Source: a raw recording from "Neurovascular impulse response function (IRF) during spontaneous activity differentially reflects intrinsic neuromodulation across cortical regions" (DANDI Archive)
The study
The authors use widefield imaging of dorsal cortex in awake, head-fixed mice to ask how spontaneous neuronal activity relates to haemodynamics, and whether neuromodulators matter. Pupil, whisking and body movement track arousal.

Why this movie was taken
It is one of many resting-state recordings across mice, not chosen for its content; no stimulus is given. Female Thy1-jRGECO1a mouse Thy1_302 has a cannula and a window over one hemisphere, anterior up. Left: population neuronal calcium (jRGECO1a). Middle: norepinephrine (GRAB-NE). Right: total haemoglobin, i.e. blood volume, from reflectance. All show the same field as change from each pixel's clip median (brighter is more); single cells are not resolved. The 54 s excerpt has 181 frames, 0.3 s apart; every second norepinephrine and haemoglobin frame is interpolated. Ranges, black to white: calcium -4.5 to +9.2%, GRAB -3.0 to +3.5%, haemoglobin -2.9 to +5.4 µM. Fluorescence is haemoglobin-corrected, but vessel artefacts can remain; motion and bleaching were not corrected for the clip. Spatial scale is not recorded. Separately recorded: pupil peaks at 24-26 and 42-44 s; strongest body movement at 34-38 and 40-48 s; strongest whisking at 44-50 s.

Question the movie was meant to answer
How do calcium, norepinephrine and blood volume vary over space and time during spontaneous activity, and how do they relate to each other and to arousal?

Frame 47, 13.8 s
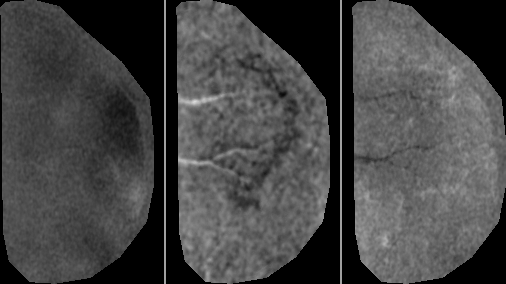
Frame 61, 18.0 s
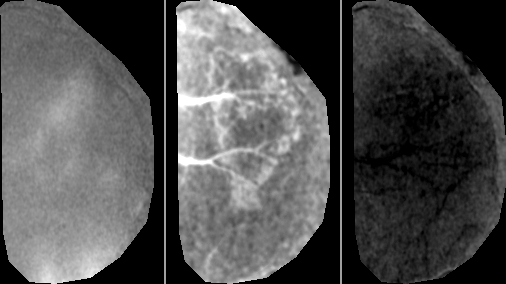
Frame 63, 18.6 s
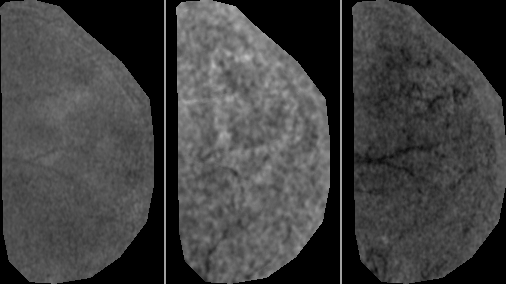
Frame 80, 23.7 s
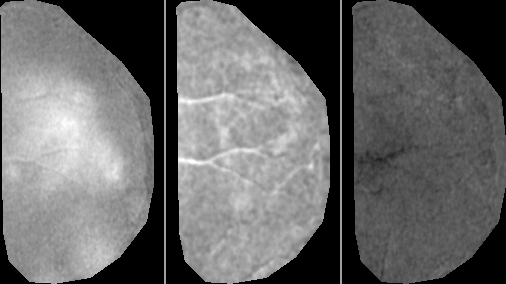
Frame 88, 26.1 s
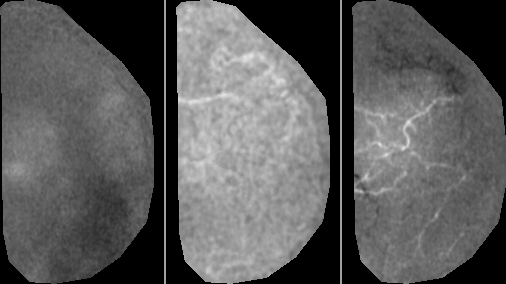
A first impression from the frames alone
Blood volume swings about every 3 s at rest, then the rhythm gives way to slower local filling. Hemisphere-wide low-blood moments fall near 9.0, 12.6, 15.3-15.9, 18.0, 21.0, 27.6, 31.2-31.8 and 34.2 s, and the regular alternation is lost once movement and strong local filling begin. This is faster than the roughly 0.1 Hz vasomotion usually described in cortex. It does not follow regional calcium. Blood pressure oscillation of the Mayer-wave type is one possible source; breathing or heartbeat aliased by the sampling is another, and displacement may add to it.

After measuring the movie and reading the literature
Cortex blood volume rises and falls about every 3 seconds
While this mouse was mostly still, blood volume over its whole imaged brain surface rose and fell together about every three seconds; shared swings of similar speed appear in all six recordings examined, so this is probably ordinary body-wide or vessel-driven fluctuation, although sampled breathing has not been ruled out.

What decides this finding could not be tested: there is no breathing, heartbeat or pressure record, and only every sixth frame of the 10 Hz haemoglobin data is in the excerpt. The cause therefore stays open.

What is seen is real in the pixels. Mean haemoglobin dips at all eight of the reader's times between 9.0 and 34.2 s. At rest the spectrum peaks at 0.32 Hz (p=0.01; 0.036 after correcting for window choice), and nearly every pixel takes part (median r 0.95). The swing is larger on the arterial-looking tree. Brain shift is not the source: removing the paired vessel-edge component leaves the rhythm unchanged (r=0.97).

Two parts of the claim fail or weaken. It is not a steady clock: the autocorrelation does not return (0.10, p=0.56), intervals vary by a third, and the whole-clip peak is not significant (p=0.145). And movement does not end it: the band is as strong in the 34-40.5 s movement bout (0.68 uM) as before (0.60), and weakens only after the filling at 41-43 s.

Field-wide swings in this band occur in 6 of 6 movies from four mice. A narrow peak passes the same window-corrected test in 3 of 6: this one, Thy1_335 and the mutant-sensor mouse, but not in the same mouse's two other movies. Both hemispheres move together in 2 of 2 movies where they can be seen (r 0.98-0.99), which suggests a systemic or brain-wide driver (inference).

Aliasing is the main threat. Power falls about 35-fold towards the top of the spectrum, unlike simulated breathing that wanders by 0.5 Hz; but steady breathing passes the same test, and a check through the faster calcium frames was weak in this movie (r=0.16).

Calcium does not predict the rhythm here (r=0.10), though calcium and haemoglobin are related in this band in 2 of 5 calcium movies. Norepinephrine is opposite to haemoglobin in 4 of 4 movies, but the mutant sensor also tends that way (-0.23), and an NE-panel pattern follows haemoglobin at 0.98, so crosstalk is sufficient.

The nearest opened paper reports a 0.1-0.3 Hz oxygen component in awake mouse cortex near the vasomotion frequency (PMC8282088); a similar wide-field study filters haemoglobin at 0.25 Hz to remove heart and breathing contamination (PMC10592480). The source paper could not be found. The best reading is ordinary global vascular fluctuation that looked regular for half a minute.

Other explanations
1. Aliased breathing or heartbeat, about 15%. The excerpt takes every 6th frame with no stated averaging, so it could create a slow rhythm; the authors' 10 Hz can itself fold heartbeat. Against: Hb power falls from about 1.5 (0.2-0.5 Hz) to 0.043 (0.65-0.83 Hz), ratio about 0.03. Simulated breathing with 0.5 Hz rate wander never gives that ratio, but 0.2 Hz wander does in 13-34% of runs and 0.05 Hz wander in 100%, so very steady breathing is NOT excluded. A second test looked for the Hb-locked fine pattern in calcium frames at 0.3 s: weak in the main movie (r=0.36 at shared frames, 0.16 at unseen half-steps), better in three others (0.36-0.51), absent in 16137828 (-0.03); inconclusive here, and unable to exclude sources near 3.0 or 3.6 Hz.
2. Tissue displacement, under 5%. The main movie's bipolar vessel-edge component correlates 0.06 raw and 0.28 in band with global Hb; removing it leaves the band signal (r=0.97, rms 0.54 to 0.59).
3. Calcium-driven response, about 5% in this clip; regression fails here but reaches r=0.31 in Thy1_301.
4. Norepinephrine-driven constriction, about 5%. NE and Hb are opposite at zero lag in 4 of 4 NE movies (r0 -0.35 to -0.74), and for 0-33.6 s here r=-0.67 with Hb 0.6 s later, p=0.02. NE regression predicts Hb in Thy1_335 (r=0.49) and Thy1_301 (0.37) but not here (-0.06). The mutant sensor is also negative (-0.23), and one NE-panel component follows Hb at |r|=0.98 here, so haemoglobin crosstalk is enough; crosstalk and a real effect are not separated.
5. Chance regularity in coloured noise: weakened by p=0.036, kept open by the whole-clip test.

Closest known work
Nearest: PMC8282088 (opened in passages). Awake head-fixed mice; cortical oxygen has a band-limited 0.1-0.3 Hz component near rodent vasomotion, and vasomotion is said to persist when neural activity is silenced. Same: frequency range, awake mouse, weak neural link. Differs: point oxygen electrodes. Left as new: only a field-wide blood-volume view of one brief regular episode.
PMC12361817 (opened in passages): awake-mouse laser speckle; transient arterial vasomotion 0.05-0.25 Hz; respiration 1-2 Hz, heart 5-10 Hz. Slightly slower.
PMC11023696 (opened in passages): mouse cortical vessels fluctuate at non-fixed rates mainly below 0.3 Hz; a 0.25 Hz visual stimulus entrains a sharp peak. Differs: stimulus and training.
PMC10592480 (opened in passages): same calcium reporter, wide-field Hb low-passed at 0.25 Hz to remove heart and breathing contamination; names systemic pressure as a possible influence.
PMC7758068 (search abstract only, not opened, a check lists the study it discusses): sleep-related blood-volume oscillations.
Mouse Mayer waves near 0.3-0.5 Hz are recalled from memory; searches found no open mouse paper, so a lead only.

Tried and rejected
Displacement (removing the edge component leaves the signal). Calcium-driven account for this clip. Loss with movement (0 of 3 movies). Steady clock (autocorrelation and intervals). Inconclusive: alias test through calcium frames; spectral fall-off as proof against aliasing (simulation shows steady breathing passes). NE account left unresolved because of crosstalk. Artery-to-tissue delay about 0.04 s, not meaningful at 0.6 s sampling.

